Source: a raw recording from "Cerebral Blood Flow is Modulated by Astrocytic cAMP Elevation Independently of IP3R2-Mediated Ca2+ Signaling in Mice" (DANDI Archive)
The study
The authors ask whether a rise in cAMP in astrocytes, the cells that wrap the brain's blood vessels, changes vessel diameter in mice, and whether this needs calcium release through IP3R2. bPAC, a bacterial enzyme that makes cAMP under blue light, is expressed in cortical astrocytes by AAV.

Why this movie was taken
It is one of several one-photon recordings of bPAC and control mice given a 25 ms blue-light pulse; it was not chosen for what it shows. This is a bPAC mouse (C57BL/6j female, about 10 weeks, ketamine-xylazine), with somatosensory cortex seen from above. Albumin-mScarlet labels plasma, so surface vessels are bright; cAMP itself is not imaged. Left: fluorescence. Right: smoothed change from the first 18 s (grey none, white brighter, black dimmer; ±5%). Bright lines along both walls mean widening, dark lines narrowing; one bright and one dark wall means movement. Even, slow brightening of all vessels can come from background bleaching. The clip covers 0 to 119.2 s in 150 frames, 0.8 s apart, each averaging four raw frames. The pulse is expected at about 19 s, but its time is not stored. Small sideways shifts were corrected and broad brightness changes divided out. Scale not recorded.

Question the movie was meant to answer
Does the diameter of surface vessels change after the light pulse, and if so which vessels, in which direction and when?

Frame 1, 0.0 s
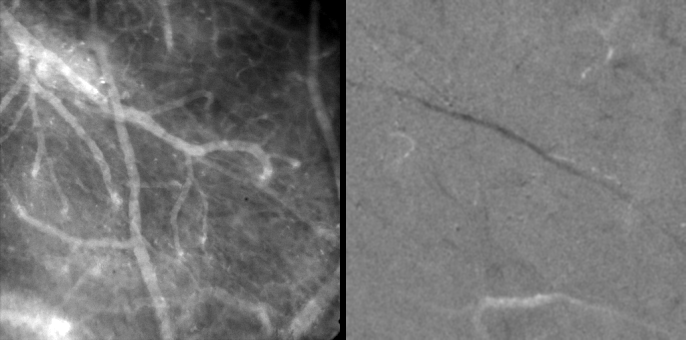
The pial vessels on somatosensory cortex carry albumin-mScarlet plasma, which outlines the lumen but not the wall. Several branches end in blunt bright tips, probably where they turn down into, or rise from, the cortex. Arterioles feed the tissue and venules drain it; this label does not separate them, although the broad trunk with converging tributaries is probably a vein. Contractile smooth muscle sets arteriolar diameter, while venules change less actively. Astrocyte endfeet cover vessels inside the cortex and contribute to the glia limitans below the pial ones, so astrocytic signals could reach this muscle. The experiment will raise astrocytic cAMP through bPAC and ask whether diameter follows; IP3R2 dependence cannot be judged from this animal alone.

The network is now at baseline, before the expected pulse, and most vessels match their 18 s average. It is not entirely still: one thin, faint vessel running beside the trunk and beyond it is darker along its length, and another faint vessel near the lower edge is brighter. Such vessel-specific differences fit spontaneous arteriolar tone changes, known under ketamine-xylazine, but neither shows a clean pair of wall lines, so slight movement or changed plasma signal remains possible. Later responses must exceed this variation.

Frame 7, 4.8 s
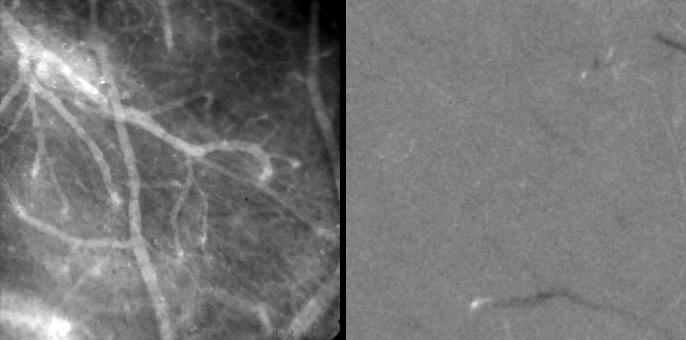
Two faint vessels are probably carrying uneven plasma past us, rather than changing calibre. In the lower vessel, a dim stretch appears at one end by 0.8 s and advances along the lumen over about 4 s, replacing the earlier bright stretch; by 4.8 s a new bright patch has entered at the same end. The thin vessel beside the trunk loses its dim stretch by about 1.6 s, clearing first from its trunk end. A short vessel at the upper edge also turns from bright to dim.

Albumin-mScarlet marks only plasma, so packed red cells dim the lumen and plasma-rich stretches brighten it; slow flow would make such packets visible. Spontaneous arteriolar tone now looks less likely for these thin vessels, but it does show in larger ones. The straight vessel crossing the trunk, the side branch that joins it and two large vessels at the edge of the field narrow together to nearly 2% below average at 2.4 s, then recover to slightly above it by 4.0 to 4.8 s. Separate vessels moving in step fit shared smooth-muscle tone, so they are probably arterioles. The trunk does not follow, as expected of a vein.

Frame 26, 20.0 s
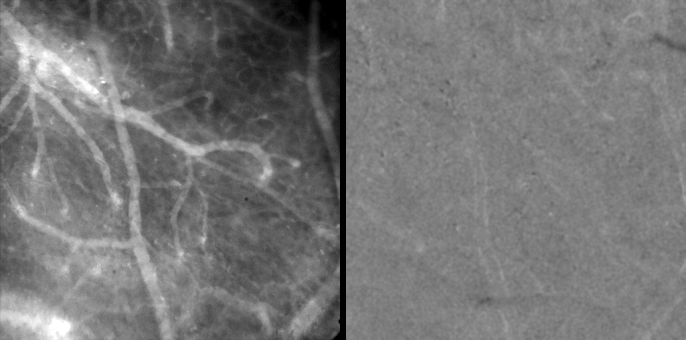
The probable arterioles are widening again at 20.0 s, as part of a slow rhythm that was already running. The straight vessel crossing the trunk, its side branch and the two large vessels at the field's edge widened together by nearly 2% at 9.6 to 11.2 s, narrowed to about 1% below average at 16.8 s, and have since reached about 2.4% above it. Faint bright lines on both walls of the straight vessel at 9.6 and 20.0 s mark these phases, and both edges move outward, so sideways movement is not the cause. The present widening starts at about 17.6 s, before the expected pulse, so I would not call it a response to cAMP, although the pulse time is uncertain. In anaesthetised mice, cortical arterioles but not venules oscillate near 0.1 Hz by about 3% of their radius (PMC10942987). The trunk and its tributaries stay still here, which supports a venous identity.

Plasma packets continue to pass through the thin vessels. The lower vessel alternates between bright and dim stretches, the one beside the trunk goes from dim to bright and back to neutral, and small capillary segments flicker. Repeated reversals support uneven red-cell flow over calibre change.

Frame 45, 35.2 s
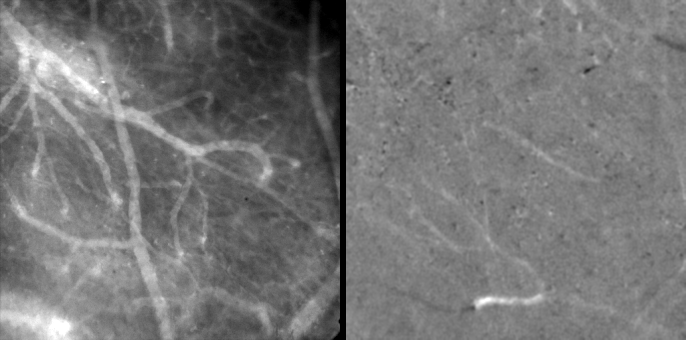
The probable arterioles pass through more than one tone cycle in the 16 s after the expected pulse, without settling at a new diameter. The straight vessel, its side branch and the two large vessels at the field's edge peak together at 20.8 s, nearly 3% above average, and narrow to almost 2% below it at 24.0 to 26.4 s. They widen again from 27.2 s and stay about 1 to 2% wide until 35.2 s. The lines on the straight vessel fade by 22.4 s and later look one-sided in places, yet both its edges move outward, so this is muscle relaxing rather than the vessel shifting. Because similar swings preceded the pulse, spontaneous vasomotion explains them without a cAMP effect. The trunk and its tributaries do not take part.

The lower thin vessel is dim at 24.8 s and near baseline at 30.4 s; by 32.8 s a bright front has entered, with a dim stretch ahead, and from 33.6 s it fills the segment. This advance fits plasma-rich blood replacing red-cell-rich blood. Fine vessels crossing the straight vessel, and the one beside the trunk, brighten as single lines. Plasma enrichment could explain this, but their walls are too close to exclude slight dilation.

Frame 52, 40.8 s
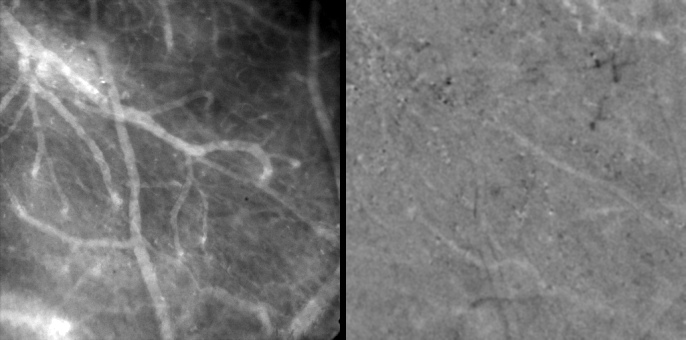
The probable arterioles are narrowing together. The straight vessel, its side branch and the two large vessels at the field's edge fall from about 2% above average at 35.2 s, through average at 36 to 37 s, to nearly 3% below it at 40.8 s. On the straight vessel a faint dark line lies along one wall from 39.2 s, and by 40.8 s dark lines lie near both walls farther along, beyond its side branch. Contracting smooth muscle would draw the lumen edges inward and remove labelled plasma from both margins. Because separate vessels contract at once, tone shared across the arteriolar network is likelier than small movement. This is the deepest narrowing so far, but it continues an oscillation that began before the pulse, so it need not be a response. The trunk and its tributaries show no matching change.

The lower thin vessel completes another plasma cycle. Its bright stretch weakens by 38.4 s, clears first from its free end at 39.2 s while continuing past the junction with fine branches, and is replaced by a dim stretch by 40.8 s. That sequence fits a packet flowing onward, followed by red-cell-rich blood, better than calibre change.

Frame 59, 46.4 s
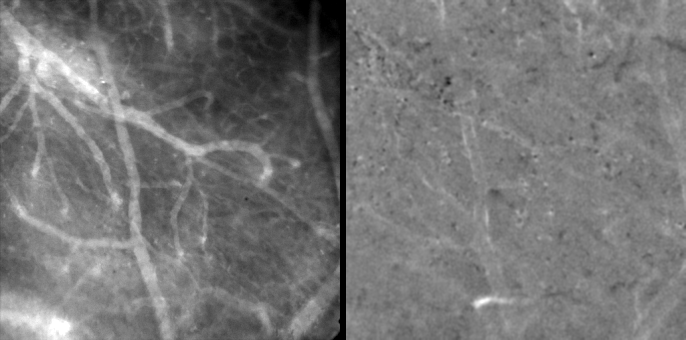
The probable arterioles now relax from their narrowest point to their widest so far, a swing of about 6% in under 6 s. Dark wall lines on the straight vessel weaken at 43.2 s and are gone by 44.8 s; faint bright lines appear at 45.6 s and by 46.4 s run along both walls of its upper part, more patchily below. Its side branch and the two large vessels at the field's edge widen at the same time, reaching about 3.5% above average overall. Relaxing smooth muscle would let plasma spread outward at both margins, and this timing across separate vessels rules against sideways movement. The trunk shows only a partial single line and keeps its calibre.

The 40.8 s narrowing was therefore one phase of the rhythm, not the start of a sustained constriction. A delayed cAMP effect could enlarge such swings, but the same rhythm ran before the pulse, so spontaneous vasomotion remains the simpler reading.

In the lower vessel, plasma-rich blood enters from 44.0 s, fades at 45.6 s and returns at 46.4 s, again consistent with uneven flow.

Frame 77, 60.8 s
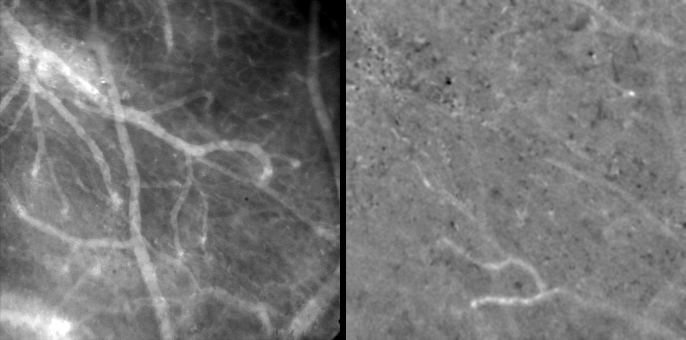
The probable arterioles close their wide phase and go through another one. Calibre returns close to average by 49.6 s, dips about 1% below it at 55.2 s, then widens again to nearly 3% at 56.8 to 59.2 s before returning to average at 60.8 s. The straight vessel, its side branch and the two large vessels at the field's edge do this together, with lines on both walls of the straight vessel at 57.6 s. Successive wide phases about 10 s apart fit vasomotion better than a single delayed cAMP response. The trunk and its tributaries hold their calibre, about 42 s after the expected pulse.

Blood composition also changes. In the thin vessel beside the trunk, a bright stretch fills most of the length by 53.6 s, then clears from the trunk end until only the far part remains, as a passing plasma packet would. The lower vessel is bright until 51.2 s, dim at 56.0 s and bright again by 58.4 s, while a fine branch meeting it stays bright through the dim phase and strengthens. The two probably carry separate streams into a shared venule, although slight dilation of the fine branch cannot be excluded.

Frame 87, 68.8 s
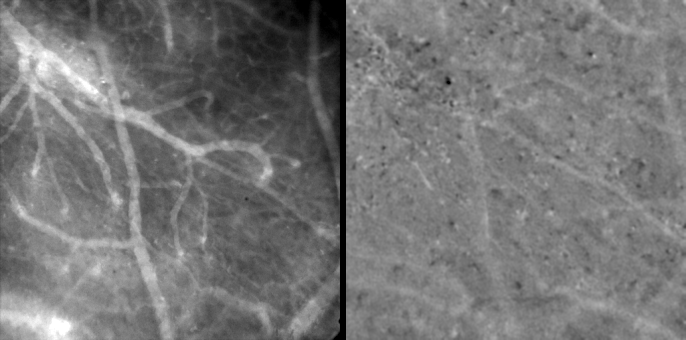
Two fine tributaries and the lower thin vessel are delivering separate streams into a shared channel, which supports my guess that this is a draining venule. The lower vessel's plasma-rich stretch is gone by 62.4 s, a new one enters at its free end at 64.8 s, and it has cleared again by 67.2 s. The fine branch stays bright meanwhile, fed first mainly by one tributary, then by both at 66.4 to 67.2 s, and fades by 68.8 s. At 64.8 s a dark line lies beside brighter plasma just past the junction, probably because the two streams run side by side before mixing. Beside the trunk, another plasma packet fills the thin vessel by 64.8 s, then fades from the trunk end.

The probable arterioles keep oscillating, but more weakly. Together they are about 1% narrow at 61.6 s, near average at 64.8 s, 1% narrow again at 66.4 s and 1% wide at 68.8 s. The straight vessel looks brighter along one wall at 68.8 s, yet both edges of its upper part have moved outward, so slight widening is likelier than movement. The trunk keeps its calibre. About 50 s after the expected pulse, no sustained diameter response is evident.

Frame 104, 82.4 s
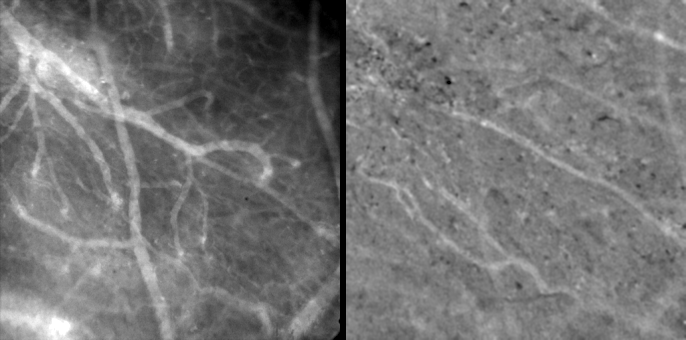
Plasma-rich blood now fills several thin vessels, while the arteriolar rhythm goes almost quiet about 50 to 60 s after the expected pulse. The straight vessel, its side branch and the two large vessels at the field's edge together stay within about 0.6% of average from 71 to 79 s, their steadiest stretch so far, then narrow by about 1% at 80.8 to 82.4 s. The lower vessel stays red-cell-rich throughout the same period, without a new plasma packet. That coincidence hints that its earlier packets depended on arteriolar pulsing upstream. The trunk shows no paired wall lines.

In the vessel beside the trunk, the brightening begins in the far part by 71.2 s, reaches the trunk by 73.6 to 75.2 s and extends past it by 77.6 s. The stretch beyond the trunk then fades first, by 82.4 s, as in earlier packets that cleared from that end. This rise lasts longer than a brief flicker, but it is a single line, so higher plasma content is likelier than dilation, although the walls are too close to tell.

The two fine tributaries dim further, then refill together from 77.6 s. By 82.4 s plasma outlines one tributary's small split-and-rejoin loop and the channel they share, while a dark line persists near the junction with the lower vessel, suggesting that its stream is still red-cell-rich.

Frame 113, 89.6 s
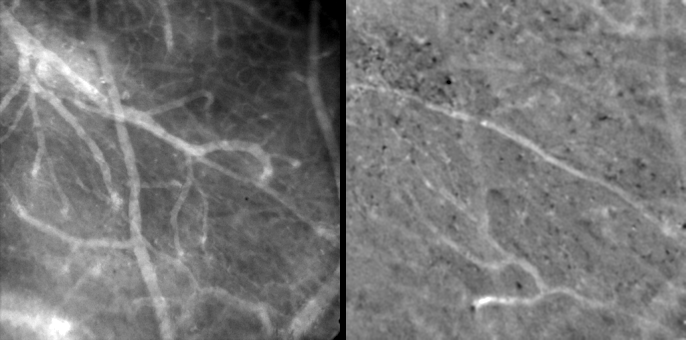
Arteriolar calibre and thin-vessel plasma start to pulse again, on similar time scales. The straight vessel, its side branch and the two large vessels at the field's edge are together nearly 1% wide at 84.8 s, more than 1.5% narrow at 88.0 s, and widening past average at 89.6 s. In the lower vessel, red-cell-rich blood persists until 83.2 s. A short plasma packet enters its free end at 84.8 s, has spread weakly to the junction by 86.4 s and is gone by 88.0 s, and by 89.6 s a stronger one fills it. Packets that come with the wide phases would fit flow pulses driven from the arterioles. The dark line past the junction at 84.8 s gives way to brightness by 86.4 s, fitting two streams that stop contrasting once both carry plasma. The fine tributaries, including the loop, fade upstream by 89.6 s while the shared channel stays bright, as expected if they drain into it.

Beside the trunk, the old packet weakens by 87.2 s, and new plasma appears first beyond the trunk, filling the vessel by 89.6 s. Flow therefore probably runs away from that end, so the far-first brightening at 71 to 77 s was probably not one advancing front.

About 70 s after the expected pulse, the trunk holds its calibre and no lasting change has replaced the rhythm.

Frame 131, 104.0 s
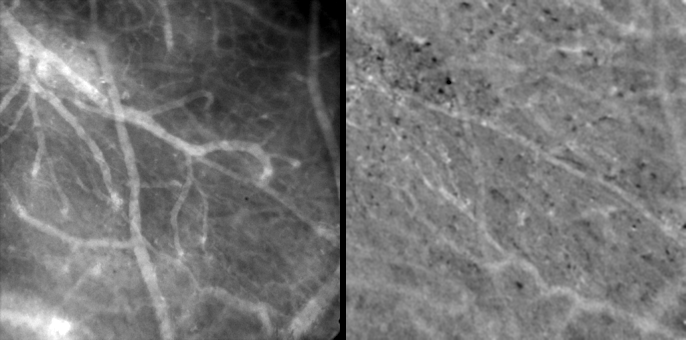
The probable arterioles have resumed clear vasomotion, but about 85 s after the expected pulse no surface vessel shows a sustained diameter response. The straight vessel, its side branch and the two large vessels at the field's edge widen together by nearly 3% at 92.0 s, narrow slightly by 95.2 s, widen by about 2% at 100.8 s and are 1% narrow at 104.0 s. The straight vessel brightens more along one wall at 92.0 and 101.6 s, but both its edges move outward, so this is widening rather than movement. The trunk does not follow the rhythm.

Separate plasma and red-cell streams continue. The shared channel and its tributaries are dim by 92.0 s. Plasma then refills the looped tributary by 94.4 s, before the channel brightens at 96.8 s, an upstream-to-downstream order that supports drainage. The lower vessel's packet shrinks to the free end by 94.4 s, is nearly gone at 96.8 s, is replaced at 99.2 s, reaches the junction by 100.0 s and has cleared by 104.0 s. The dark line past the junction returns at 99.2 s, again fitting side-by-side streams.

Beside the trunk, plasma content falls and rises, then is lower by 104.0 s, when a dark streak beside that vessel may mark red-cell-rich blood from a side branch.

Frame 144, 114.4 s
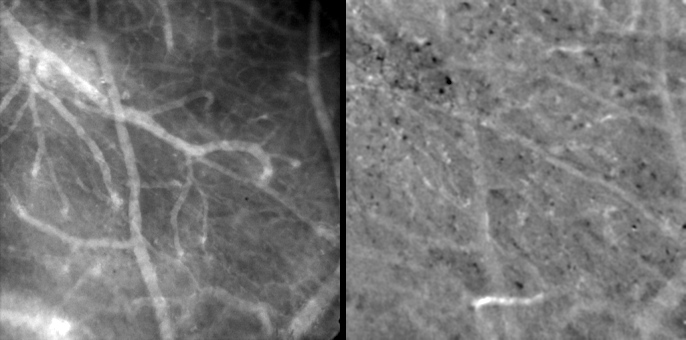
The lower thin vessel now receives two plasma-rich packets in quick succession, and the probable arterioles widen twice at nearly the same times. Together, the straight vessel, its side branch and the two large vessels at the field's edge go from 1% narrow at 106.4 s to 2% wide at 108.8 s, ease to near average at 112.0 s, and are about 2% wide again at 113.6 to 114.4 s. In the lower vessel, plasma appears at its free end at 108.8 s and reaches past the junction by 111.2 s. By 112.8 s it has shrunk to the free end, and by 114.4 s plasma extends almost to the junction again. Moving fronts fit alternating plasma-rich and red-cell-rich inflow, and their timing suggests that arteriolar tone upstream helps set it.

Beside the trunk, plasma peaks around 105.6 to 107.2 s, then clears from beyond the trunk first, while the far part is still bright at 108.8 s. This supports flow away from that end. The looped tributary and shared channel dim on their own schedule.

The straight vessel looks brighter on one wall at 114.4 s, but both edges have moved outward, so it has widened. The trunk shows no wall pair. About 95 s after the expected pulse, these are still brief cycles rather than a lasting response.

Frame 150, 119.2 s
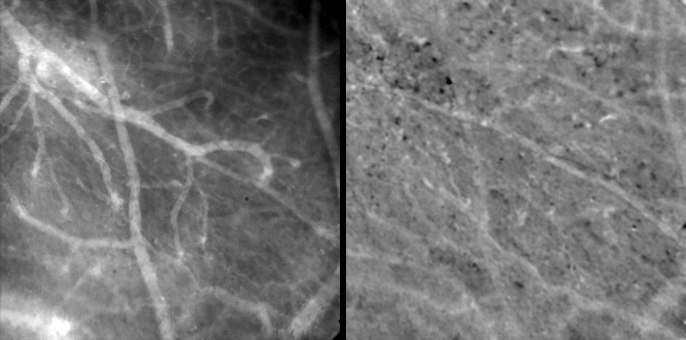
The recording ends with arteriolar tone and thin-vessel blood composition both still cycling, about 100 s after the expected pulse. The straight vessel, its side branch and the two large vessels at the field's edge leave their wide phase after 115.2 s, are nearly 1% narrow at 116.8 s and close to average at 119.2 s. The straight vessel keeps a weak brightness across its width, which background bleaching could produce. The side branch still measures about 2% above its early width, mainly at one edge, so a small lasting change there is doubtful. The trunk shows no wall pair.

The lower vessel stays plasma-rich to 116.0 s, then dims along its whole length, its free end last, and nears baseline by 119.2 s. A single packet flowing from that end should clear there first, so its inflow probably mixes gradually or moves too fast to track here; some calibre change cannot be excluded. Meanwhile the fine branch meeting it brightens, as does the vessel beside the trunk, from about 116 s.

This recording therefore shows spontaneous vasomotion in probable arterioles but no clear evidence of a response to the pulse. It cannot show whether cAMP rose, or exclude small changes or responses in deeper vessels.

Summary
Surface vessels on somatosensory cortex carry albumin-mScarlet plasma, so their brightness reflects both lumen size and the plasma-to-red-cell ratio. Smooth muscle sets arteriolar calibre, and astrocytes could influence it through endfeet and the glia limitans. The straight vessel crossing the trunk, its side branch and two large vessels at the field's edge widen and narrow together, usually by 1 to 3%, roughly every 10 s. This was under way before the expected pulse and fits vasomotion, which in anaesthetised mice runs near 0.1 Hz in arterioles but not venules (PMC10942987). They were narrow at 2.4, 16.8, 25.6 and 40.8 s, and wide at 10, 20.8, 35, 47, 57.6, 92, 100.8, 109 and 114 s, with a quiet spell at 71 to 79 s. The trunk and its tributaries did not share the rhythm, as expected of veins. Thin vessels alternated between bright and dim throughout; moving fronts suggest passing plasma-rich and red-cell-rich blood, probably in draining venules. By 119.2 s many vessels were weakly brighter across their width, as background bleaching could produce.

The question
Diameter did change, but as spontaneous cycles in the probable arterioles rather than as a sustained response to the pulse. Both lumen edges moved, and in step across separate vessels, so this was not sideways movement. The widening that peaked at 20.8 s began at about 17.6 s, before the expected pulse, although the pulse time is uncertain. Averaged over 20 s periods, the four vessels together stayed within 1% of their early width. Individual segments drifted more, down by about 1.6% in the middle of the straight vessel at 80 to 100 s and up by about 3% in the side branch at the end, partly at one edge. The trunk showed no convincing paired change. Swings were largest at 40.8 to 47 s, but with only about two cycles before the pulse, one recording cannot show that the pulse enlarged them. The answer is therefore partial. Small changes, and changes in thin or deeper vessels, cannot be excluded. Pulse delivery, bPAC expression and cAMP are not visible, so this recording cannot show that astrocytic cAMP lacks a vascular effect, nor test IP3R2.

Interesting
1. Plasma-rich blood tends to enter the lower thin vessel about 0.8 s after the arterioles widen and reaches its junction about 1 s later (correlation about 0.56, far above chance), and it stays red-cell-rich while their rhythm is quiet at 71 to 79 s. Vasomotion may therefore change how red cells divide upstream, or drive flow pulses. I am fairly confident about the timing, less about the mechanism. Two-photon line scans with labelled red cells, alongside arteriolar diameter, would test it.

2. The lower vessel and its neighbouring branches cycle separately, and a dark line appears past their junction as plasma enters the lower vessel, at 57.6, 64.8, 84.8, 99.2 and 108.8 s. Two streams may run side by side in a shared venule before mixing. Confidence is moderate. Fast imaging of red cells across the junction would test it, as would tracing the network to a known vein.

3. The vessel beside the trunk usually clears from beyond the trunk, yet brightened far end first at 71 to 77 s. Separate side inputs, or briefly slowed or reversed flow, could explain this. Confidence is low. Repeated line scans at several points would show flow direction.

